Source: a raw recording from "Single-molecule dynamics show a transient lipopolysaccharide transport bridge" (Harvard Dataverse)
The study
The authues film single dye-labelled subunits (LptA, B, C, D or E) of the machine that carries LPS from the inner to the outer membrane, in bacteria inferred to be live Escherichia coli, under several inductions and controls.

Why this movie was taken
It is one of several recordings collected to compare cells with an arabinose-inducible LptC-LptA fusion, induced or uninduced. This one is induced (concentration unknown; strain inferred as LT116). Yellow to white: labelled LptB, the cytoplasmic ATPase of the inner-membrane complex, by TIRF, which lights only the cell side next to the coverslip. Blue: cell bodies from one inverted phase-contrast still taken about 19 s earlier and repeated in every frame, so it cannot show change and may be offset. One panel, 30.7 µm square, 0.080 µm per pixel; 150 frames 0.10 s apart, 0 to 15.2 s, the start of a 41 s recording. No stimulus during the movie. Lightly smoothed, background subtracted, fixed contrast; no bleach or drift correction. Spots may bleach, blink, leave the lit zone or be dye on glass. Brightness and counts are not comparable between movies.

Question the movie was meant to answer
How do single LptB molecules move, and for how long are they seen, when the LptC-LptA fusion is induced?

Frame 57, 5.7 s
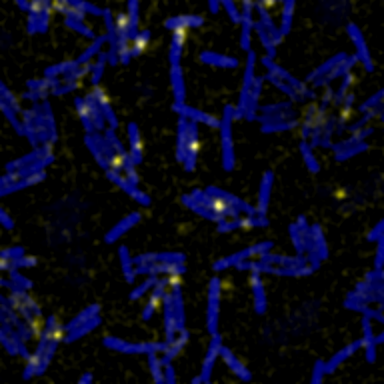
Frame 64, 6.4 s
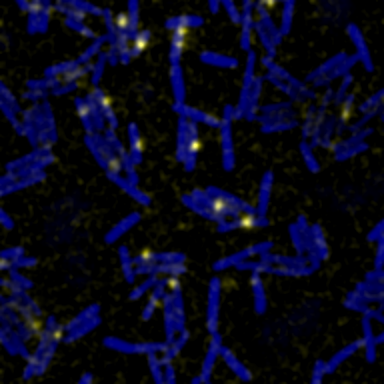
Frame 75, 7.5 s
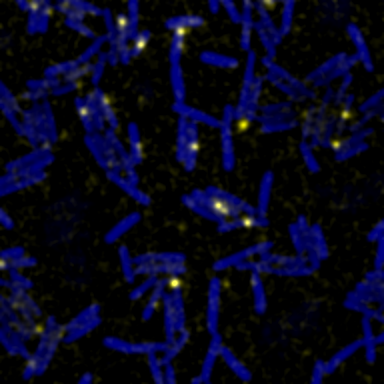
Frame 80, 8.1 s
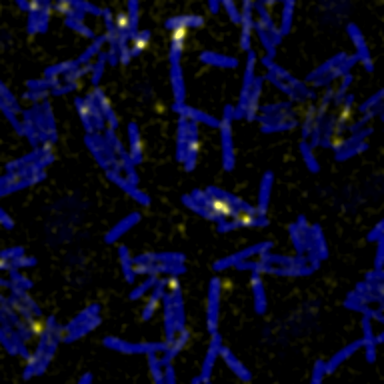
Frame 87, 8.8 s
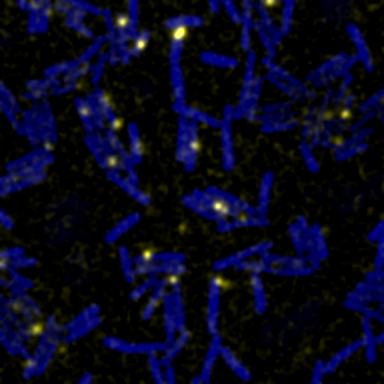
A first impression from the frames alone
A 'held' LptB shifts about 0.5-0.6 µm along the cell and returns within 3.5 s. The notes say this LptB brightens and holds. Read by eye across the sheets, it moves from the bundle edge at 5.6-5.7 s down along the lower cell's axis, is farthest at about 8.1-8.2 s, and is back near its start by 8.9-9.1 s. It hardly shifts sideways, and the central-cluster spot and nearby cell-free dye do not shift with it, so stage drift is unlikely. The return is mostly between 8.7 and 8.9 s. One reading is an LptB complex on a loose or corralled anchor, between fully bridged and freely diffusing. The main rival is two emitters about 0.5 µm apart: the far one dominates in the bright phase (6.9-8.2 s), and the near one is left when it goes dark. Either reading changes the claim that only one molecule travelled.

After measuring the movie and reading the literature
A transporter spot drifts, pauses, then returns
A fluorescent LptB spot at one end of a bacterium moves about half a micrometre, slows along that direction for two seconds and comes back; two fixed lamps do not explain it, but one event cannot tell a molecular hold from chance or a handover.

LptB is the cytoplasmic ATPase of the complex that lifts LPS out of the inner membrane. Bound into a bridge to the outer membrane it should stand still; unbound it should wander. The first reader noticed an LptB spot at a cell end that moved half a micrometre and came back, and asked whether one molecule travelled or two lamps traded brightness.

What could not be tested comes first. No partner is labelled, and bleaching steps cannot be read after smoothing and saturation. This is one event, in 1 of 3 bouts at this cell end, picked after the fact.

The movement is real. The spot goes from y = 276 to 282-284 px between frames 53 and 64, stays until 84 and is back at 276 by 88: 0.48-0.60 µm. The field drifts by at most 0.6 px. The haze of the lower cell stays within 1 px, in a test that detects an injected 6 px shift.

Two fixed lamps do not explain it. They would stretch the spot to sigma 4-5 px at half-way; it stays at 3.1-3.6, and a moving spot fits better than two or three fixed ones. A handover to a second, mobile emitter remains open: brightness and position step together at frames 56-57 and 63-64.

The round trip alone is unremarkable. One-rate diffusion makes it in 0.4-7% of simulated tracks, and 21 of 308 real tracks in six movies go out and back by 0.40 µm. The stay is rarer: trip plus a stay this tight arises in at most 0.016% of runs, in a flat box or on a curved cell end. But the looser version was found in 2 of 199 tracks, after searching many windows, where 0.1-0.3 or more are expected by chance. And although steps along the cell fall from 1.22 to 0.53 px, sideways steps do not (0.65 and 0.62). A true pause is therefore about even odds.

Could processing have made it? Smoothing in space cannot move a spot by 6 px. The 0.1 s exposure averages fast motion, and TIRF flattens a curved end; both were included in the simulations. The 15 s excerpt and spot-rich crop limit counts, not this event.

Fusion induction is not implicated: 2 of 145 induced and 0 of 54 uninduced tracks are too few to compare.

The source paper could not be opened; its title and papers citing it say that the bridge is transient. The nearest opened result is TolA slowing when linked to the outer membrane (PMC5852019). What is left as new is a single LptB track with a possible pause, of unknown cause.

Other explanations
1. Two fixed emitters trading brightness, the first reader's main rival (about 5%). Against: no stretching at mid-path, worse fit, positions beyond both points (275.9, 283.8). For: over all frames brightness and y correlate (rho 0.64).
2. Handover between emitters, at least one mobile (about 20%). For: brightness and position step together at 56-57 and 63-64; a 3.1 px jump at 87-88; three bouts at one cell end. Against: narrow spot at mid-path, and no doubling.
3. Ordinary slow diffusion without binding (about 35%; overlaps with a single emitter). MSD at 0.4 s gives D along y about 0.04 µm²/s (calculated). The round trip alone occurs in 0.4-7% of null runs, so it is unremarkable among many tracks. Against: the tight 2 s stay.
4. The cell end sliding (about 5%). Against: the haze of the lower cell shifts at most 1 px, and an injected 6 px shift was read as 7. Rocking would be missed.
5. Projection of a curved cell end: motion up the side would look still. Simulated; it makes the trip, but trip plus stay in at most 0.016%.
6. Stage drift: excluded by fixed neighbours.
7. A corral or loose tether: not needed (inferred); a cell end limits range by shape.

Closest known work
Nearest opened: PMC5852019 (passages). Same: an E. coli inner-membrane protein (TolA), tracked by single-molecule TIRF, loses mobility when linked to the outer membrane. Differs: colicin-made link, population averages, no switching within one track in the passages read. Left as new: one LptB track with a pause, cause untested.
- PMC10842706 (source; could not be opened). Same system; by title, a transient bridge.
- PMC5147803 (opened, passages). TonB is confined to 0.27 µm radius; no stop-and-go in the passages read.
- PMC4276291 (opened, passages). TatA-GFP at 0.13 µm²/s, a comparison rate.
- PMC9114391 (abstract only). Stop-and-go of the mitochondrial TOM complex; other membrane.
- PMC5691105 (abstract only). Seconds-long immobilisations of membrane proteins in animal cells.

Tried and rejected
- Two and three fixed emitters: worse fit, wrong width.
- Drift and repeated frames: none.
- Cell sliding: haze stays put, with a passed positive control.
- Curved-end projection: does not give trip plus stay.
- Brightness following position: strong over all frames (rho 0.64), weak in the main visit (integrated, 0.23, p = 0.16) and in the other visits (0.13).
- Link to fusion induction: plain excursions 13 of 224 induced (this movie included) against 8 of 84 uninduced; full move-hold-return 2 of 145 against 0 of 54. Too few to say either way.
- Directed motion: the outward path fits 0.40 µm/s, but stops at frames 58-61.

